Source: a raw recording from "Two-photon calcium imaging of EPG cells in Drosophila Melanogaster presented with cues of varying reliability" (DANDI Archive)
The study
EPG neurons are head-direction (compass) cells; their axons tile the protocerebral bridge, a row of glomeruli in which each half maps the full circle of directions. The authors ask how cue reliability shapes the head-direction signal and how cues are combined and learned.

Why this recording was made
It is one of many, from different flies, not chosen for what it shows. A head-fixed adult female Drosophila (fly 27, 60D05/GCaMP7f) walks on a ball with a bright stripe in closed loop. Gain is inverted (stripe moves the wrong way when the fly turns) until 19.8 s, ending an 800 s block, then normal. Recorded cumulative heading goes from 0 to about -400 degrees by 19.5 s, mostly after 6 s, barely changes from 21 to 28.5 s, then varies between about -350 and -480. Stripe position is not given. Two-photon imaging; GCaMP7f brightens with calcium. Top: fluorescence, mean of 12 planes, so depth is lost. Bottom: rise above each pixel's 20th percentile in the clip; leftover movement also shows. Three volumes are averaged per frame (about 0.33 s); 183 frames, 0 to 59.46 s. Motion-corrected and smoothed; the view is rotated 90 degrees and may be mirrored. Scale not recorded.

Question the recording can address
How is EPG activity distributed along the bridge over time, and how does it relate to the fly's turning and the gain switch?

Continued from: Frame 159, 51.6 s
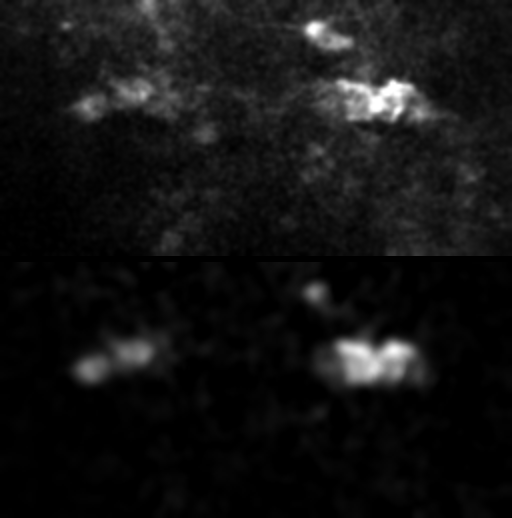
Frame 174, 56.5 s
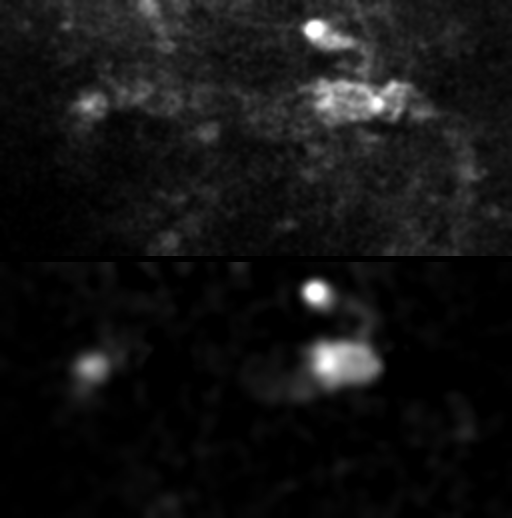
The compass bump holds for about two seconds, then rotates further medially in the brighter half and nears the end of the mapped row. Through 53.3 s EPG calcium tightens around the large medial glomerulus and its lateral neighbour. After slight widening on both flanks at 54.2 s, the medial edge becomes strongly active by 54.9 s. By 56.5 s that edge leads and the lateral neighbour has lost most of its signal, while the other half has shifted to its lateral glomeruli, with a faint rise at the outer end. Recruitment ahead and silencing behind fit a sweep over adjacent EPGs, with inhibition clearing the trailing side. Recorded heading turns by about 38 degrees from 54.0 to 55.5 s in the direction that went with medial shifts since 34 s, so turning is the probable drive.

Faint activity further toward the midline shows the bump's leading edge nearing the seam of the map, but the outer arm is too weak to show a wrap.

The presumed soma is already bright at 53.3 s while the medial edge is silent, which ties it to the large medial glomerulus. By 56.5 s a curved process connecting it toward the bridge is clearer, strengthening its identification as an EPG.

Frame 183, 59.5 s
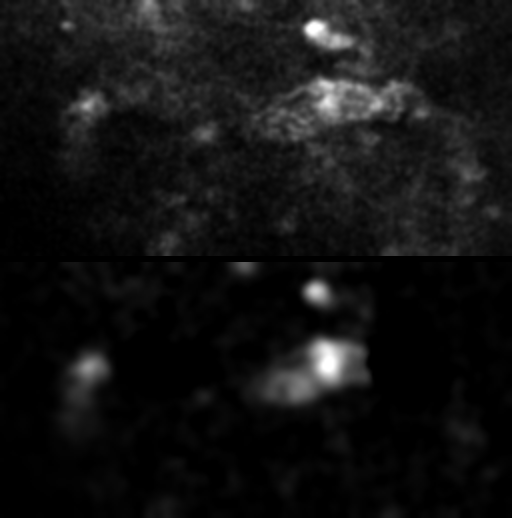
The compass bump rotates further toward the midline in the brighter half, steps back and then starts out again. By 57.2 s the large medial glomerulus loses most of its EPG calcium while glomeruli nearer the midline fill, and these are strongest at 58.2 s. The other half matches by extending to its outer end. By 58.8 s the large glomerulus is active again and both leading ends have dimmed; at 59.5 s both recover. The outer arm stays almost silent, so the bump nears the map's end without a clear wrap. Recorded heading also turns onward to 57.0 s and back by 24 degrees at 58.5 s, so small alternating turns through PEN and stripe inputs are the likely drive.

The presumed soma dims to 58.2 s, rebounds by 58.8 s as the large glomerulus refills, then fades slightly, while its curved process weakens and returns. This is strong support for one EPG.

Since 28.5 s bump position has followed the recorded heading closely, about 1.2 degrees per degree and always in the same sense, as at 6 to 9 s and opposite to 10.5 to 16.5 s. Without stripe position the movie still cannot show whether the mapping was relearned.

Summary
EPG neurons hold the fly's heading as a bump of activity. In other work, local excitation and broad inhibition sustain it, PEN neurons rotate it and ring neurons tie it to visual cues. Here GCaMP7f shows one copy in each bridge half, and the copies move together, typically within about 10 degrees: medially in one, laterally in the other. The bump makes a brief excursion (2.0 to 3.3 s), holds until 6.2 s, wavers, then rotates the opposite way to lie across the seam of the map (8.2 to 9.5 s). It swings back at 12.1 s and advances stepwise with small reversals until 17.6 s. From 18.0 to 18.9 s it flattens into weak activity over most of the bridge, then re-forms near its old site by 19.6 s. No abrupt remapping follows the gain switch at 19.8 s, only a transient shift of about 50 degrees. Activity weakens from 23.5 s while heading is nearly steady and recovers by 30.4 s. The bump then alternates among a few neighbouring glomeruli, is broadest at 42.5 to 44.4 s, compact at 44.8 to 49 s, and ends near the medial end of the brighter half.

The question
Largely, for distribution and turning; not for learning. Activity usually fills two to four neighbouring glomeruli per half, in matched copies (0.0, 12.1, 19.6, 35.9, 59.5 s), and is occasionally near-uniform (6.9, 18.0 s). After the switch, bump position follows recorded heading from 28.5 to 58.5 s (correlation -0.91, about 1.2 degrees of bump per degree turned). Before it, the relation changes sign: the bump moves in that same sense at 6 to 9 s, but in the opposite sense, about one to one, at 10.5 to 16.5 s. That reversal fits control passing from self-motion to the inverted stripe, though it rests on few heading samples. The bump also moves with almost no recorded turning (2.0, 21.6, 22.9 to 27.1 s). The switch causes no visible jump, but little turning until 28.5 s makes that a weak test. Without stripe position, relearning and the controlling input remain inferred.

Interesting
1. A body off the bridge follows one large glomerulus of the brighter half with a lag of about 0.7 s (correlation 0.86; 17.0, 33.7, 51.6, 58.8 s) and hardly responds to a brief rise at 50.0 s. It is probably an EPG soma, with slower calcium than its terminals; I am fairly confident. Single-cell labelling or tracing through unprojected planes would test this.

2. Under inverted gain the bump reverses its relation to turning (near 10 to 12 s) while the fly keeps turning the same way. I have moderate confidence that the stripe takes over. In rough measurements from other flies of this dataset, normal gain gave the same sense as here after the switch, and inverted gain gave either sense. Align bump, stripe position and heading across the whole 800 s block, and repeat in darkness.

3. The bump flattens for about a second (18.0 to 18.9 s) and then recovers near its old position. The flattening is clear; its cause is not. Conflicting self-motion and stripe inputs may destabilise the estimate, or a fast jump may be blurred by averaging. Compare such episodes between gains at full volume rate, then silence Delta7 cells.

